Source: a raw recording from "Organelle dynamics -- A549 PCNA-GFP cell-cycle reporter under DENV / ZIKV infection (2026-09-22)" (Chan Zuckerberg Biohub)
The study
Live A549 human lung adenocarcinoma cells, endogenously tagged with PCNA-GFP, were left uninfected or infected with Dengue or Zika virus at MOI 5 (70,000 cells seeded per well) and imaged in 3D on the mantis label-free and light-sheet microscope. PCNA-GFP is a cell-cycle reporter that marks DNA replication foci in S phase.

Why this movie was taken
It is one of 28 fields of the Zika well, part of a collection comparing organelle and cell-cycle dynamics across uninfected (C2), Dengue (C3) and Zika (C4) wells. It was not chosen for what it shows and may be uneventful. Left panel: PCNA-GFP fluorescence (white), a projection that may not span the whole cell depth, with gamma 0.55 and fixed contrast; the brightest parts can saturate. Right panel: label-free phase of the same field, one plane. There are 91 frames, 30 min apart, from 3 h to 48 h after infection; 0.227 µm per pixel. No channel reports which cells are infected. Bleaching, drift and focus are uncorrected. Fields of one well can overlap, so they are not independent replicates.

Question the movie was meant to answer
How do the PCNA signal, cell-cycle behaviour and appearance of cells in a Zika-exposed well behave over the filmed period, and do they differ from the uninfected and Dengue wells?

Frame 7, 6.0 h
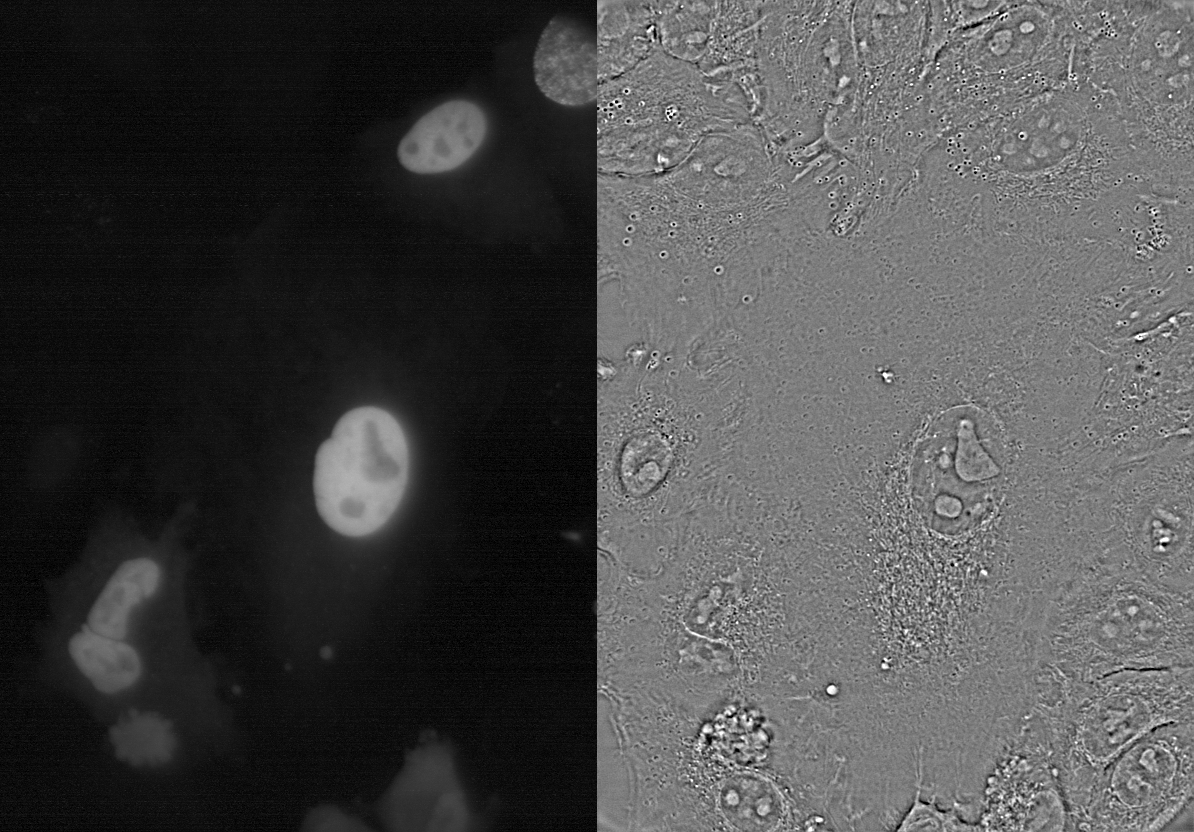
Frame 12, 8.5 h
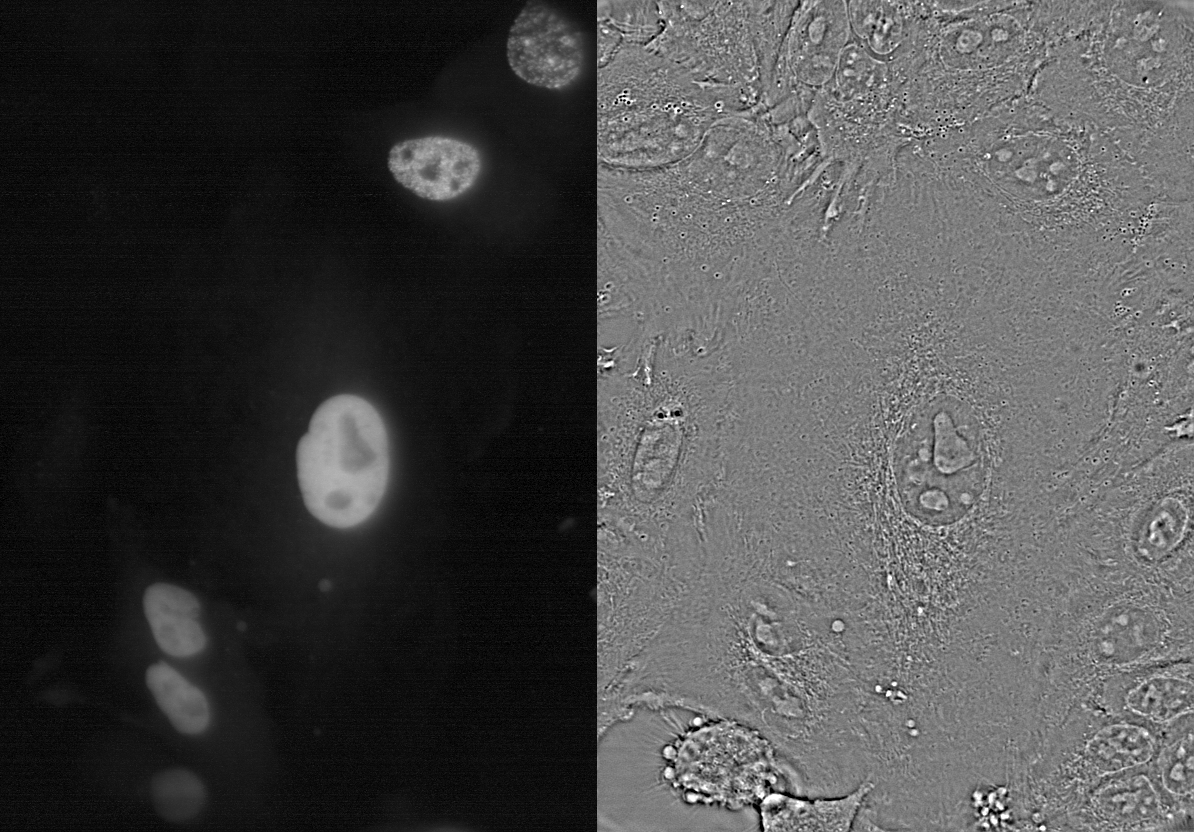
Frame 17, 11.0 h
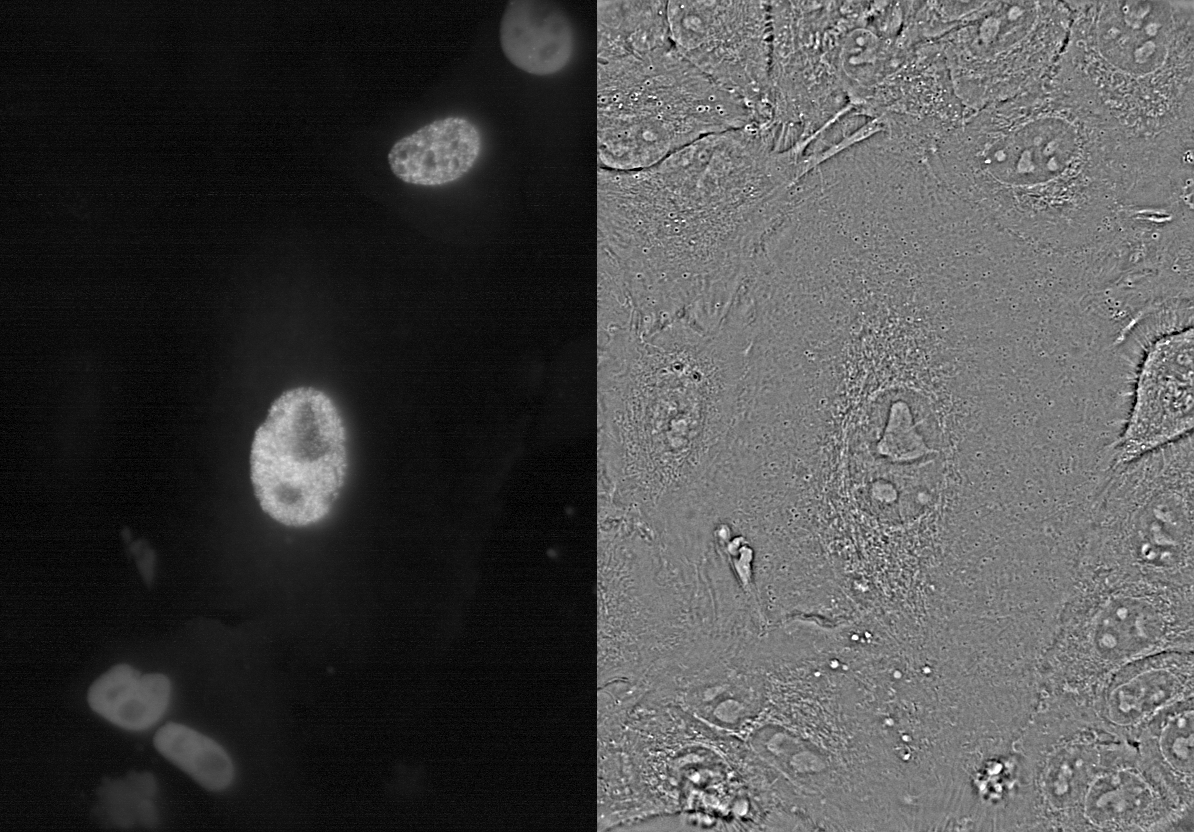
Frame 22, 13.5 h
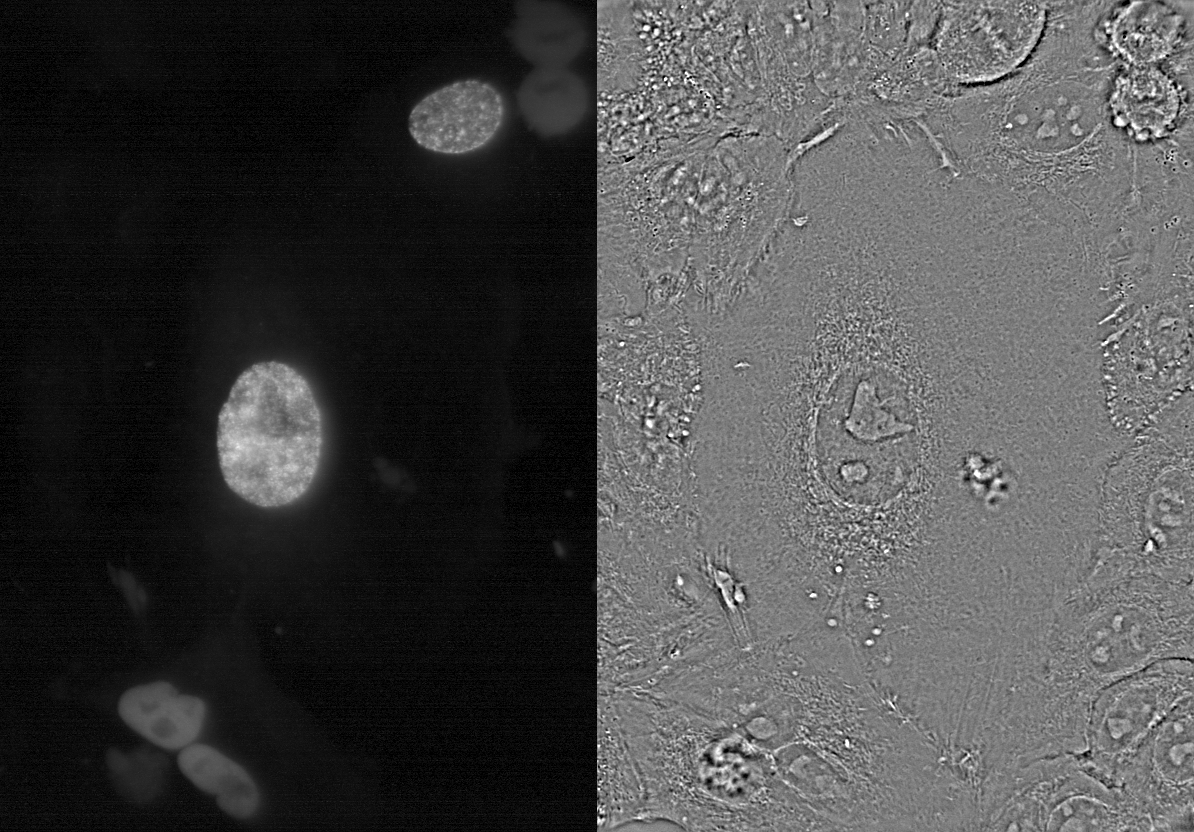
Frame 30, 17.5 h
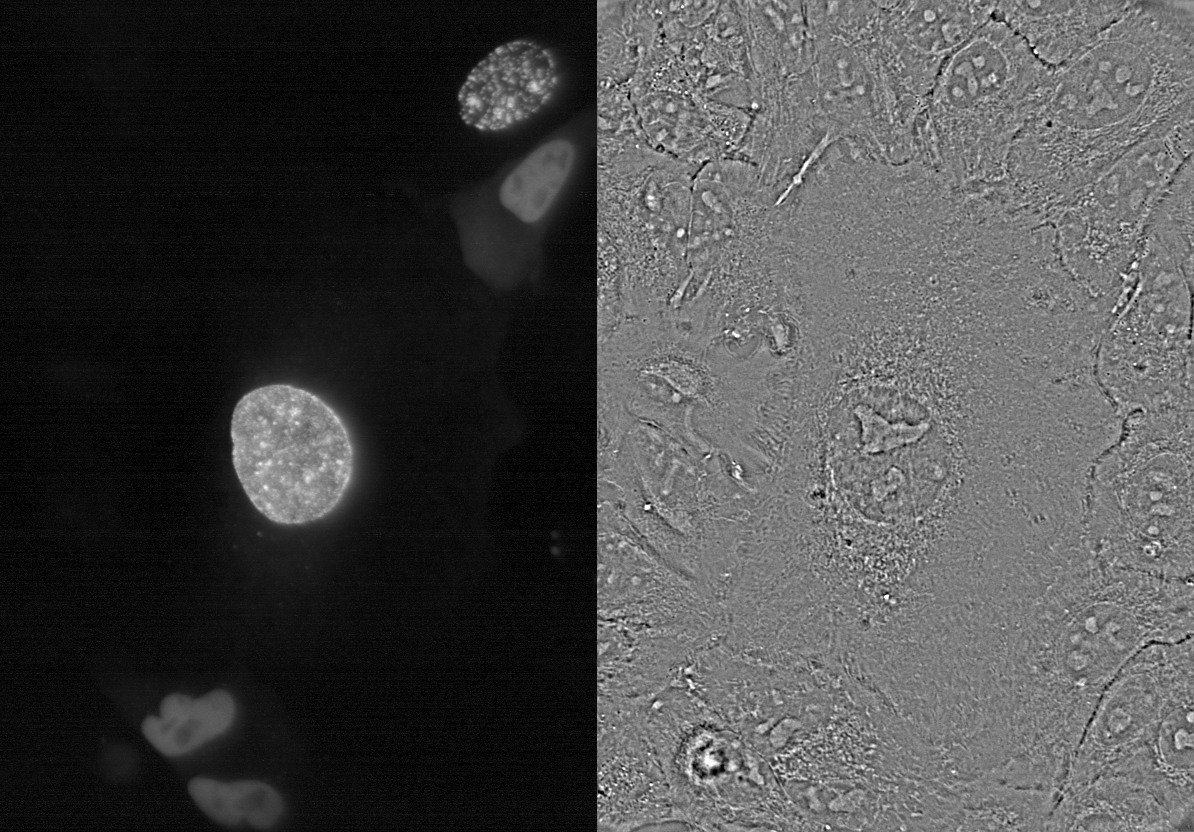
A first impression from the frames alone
Nuclei already in or near S phase replicate, but no nucleus born during the film is seen to start S phase. Frames: two nuclei start forming foci early (upper cell 6.5 h, central cell 9 to 9.5 h), and another is already replicating when it enters. No onset is seen after that. The sisters stay smooth for about 42 h, the 13.5 h daughter for about 24 h until it is lost near the right border, and the horseshoe nucleus while it can be followed. Established: cells can pass S-phase entry and finish replication even when later G1 cells are blocked. Inference: the field may show a selective failure of new S-phase entry rather than a general replication block. Infection, p53/p21 signalling from abnormal mitosis, cumulative light dose and contact or damage signals are all candidates. Very few lineages are involved, and two of the three passed through abnormal mitoses.

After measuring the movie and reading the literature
Newborn nuclei not seen copying DNA here
In this Zika-exposed field none of the four nuclei that could be followed after three divisions was seen to begin copying its DNA, but 5 of 12 newborn nuclei in two other Zika fields did begin, and long pauses like this are already known in uninfected cells of this line.

The tests that would show a cause, infection status, p21, EdU and full-depth stacks, cannot be run on this film. The comparison with uninfected cells was run and is inconclusive.

A cell that starts copying its DNA gathers PCNA into bright nuclear foci. Early in this Zika-exposed field this is plain: the upper nucleus switches on at 6.5 h and the large central nucleus at about 9.5 h, while a third enters already replicating. Afterwards, 0 of 4 followed newborn nuclei, from three divisions, show foci. The two nuclei of the first division stay smooth to 48 h, focus index at most 0.028, against about 0.05-0.3 during replication. They travel together, probably in one binucleate cell, so they may be one event. A daughter of the 13.5 h division is smooth by eye for about 24 h, and a horseshoe nucleus for about 14 h. The horseshoe's index passes the cut-off in several frames (up to 0.071), which I read as edges of thin lobes. The projection could hide deep foci, but shows them in neighbouring nuclei.

The observation stands; the wider inference is weaker. In two other Zika fields 5 of 12 newborn nuclei enter S, including two that seem to share one cell, and one cell whose sister stays smooth for 43 h. An absolute block is therefore excluded in this well. A lower rate is not. In three Zika fields 5 of 16 enter, against 14 of 26 in two uninfected fields (log-rank p 0.06). Removing this movie gives p 0.28; counting divisions gives 3 of 9 against 9 of about 13 (a check table). Some evidence runs against my reading: Zika entries at 12-13 h are later than the uninfected 6-11.5 h, and no uninfected newborn was smooth beyond 19.5 h, though few could be followed that long.

Abnormal division is not a sufficient cause, because an uninfected three-nucleus cell replicates. Light alone is unlikely, because uninfected nuclei still start S at 40-47 h.

Best supported is ordinary post-mitotic quiescence. In the nearest paper opened, about 21% of A549 cells leave mitosis into a low-CDK2, p21-dependent state without virus. Similar arrest follows inherited damage in RPE-1 cells. What remains new is an individual long-lasting case in a Zika-exposed well. The record reports no such analysis. Scoring all 84 fields by lineage, with p21, EdU and viral staining, would separate the readings.

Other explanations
1. Zika exposure lowers the chance or delays the time of S entry in newborn cells (partial, not absolute): about 25%. For: 5 of 16 newborn nuclei entered in three Zika fields against 14 of 26 in two uninfected fields; among those resolved by 14 h, 5 of 14 against 14 of 19, Fisher p 0.04; log-rank p 0.06. Against: without the main movie, which suggested the idea, 5 of 12 and log-rank p 0.28. Counted by division (at least one daughter enters) it is 3 of 9 against 9 of about 13, p about 0.19 by hand from the same table, with unequal follow-up. All fields of a condition share one well. Births were chosen by eye, some nuclei in both conditions were left out, and in crowded uninfected field C2_0064 the birth time of one nucleus censored at 17 h may be later.

2. Tetraploidy or abnormal mitosis alone blocks S: about 6% as a sufficient cause, plausible as a contributor. Against: an uninfected cell with three nuclei enters S at frames 15-18 and the apparently binucleate Zika cell enters; normal-looking C4_0031 daughters do not. For: uninfected multilobed nuclei in C2_0095 also stay smooth for 19.5 h.

3. Light dose or crowding: about 5% alone. Uninfected nuclei in the same imaging series still start S at 40-47 h. Local density was not measured.

4. Missed foci (projection depth), focus or bleaching: about 4%. Nucleoli stay sharp and FI is normalised, but full-depth stacks were not checked.

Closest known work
PMC11876327 (opened in part) is nearest. Same: A549 with endogenously tagged PCNA, live imaging, a fraction of unperturbed cells enters p21-dependent quiescence after mitosis. Differs: no virus, low density. What is left as new is only an individual case in a Zika-exposed well, including a probable binucleate cell smooth for about 44 h.

PMC5364389 (opened in part). Same: tagged PCNA, post-mitotic G1 arrest after damage inherited from the mother's S phase (22%, 50/222, of unperturbed cells in one experiment); one sister alone can carry damage foci. Differs: RPE-1, no virus.

PMC12316910 (abstract only): prolonged mitosis gives p53-dependent G1 arrest, and G2 damage gives tetraploid cells arrested in G1; no virus.

PMC5133962, PMC5180086, PMC5303270 (abstracts only): Zika with p53 activation, impaired cell cycle, mitotic or centrosome abnormalities in neural progenitors and other lines; the abstracts show no birth-to-S tracking in A549.

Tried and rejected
First segmentation missed very large nuclei and split bright ones; limits were relaxed. Automatic tracks jump between neighbours and through mitosis, so births and censoring were set by eye. An absolute failure of S entry in the Zika well was rejected (C4_0139, C4_0031). Tetraploidy as a sufficient block was rejected because multinucleate cells replicate. 'Nothing in the Zika well starts S after 9.5 h' was rejected: in C4_0139 nuclei present from the start begin at frames 21, 33 and 42 (13, 19 and 23.5 h). Dengue scoring was abandoned (crowding and death). One uninfected and two Zika fields on the list were not opened (five-movie limit).

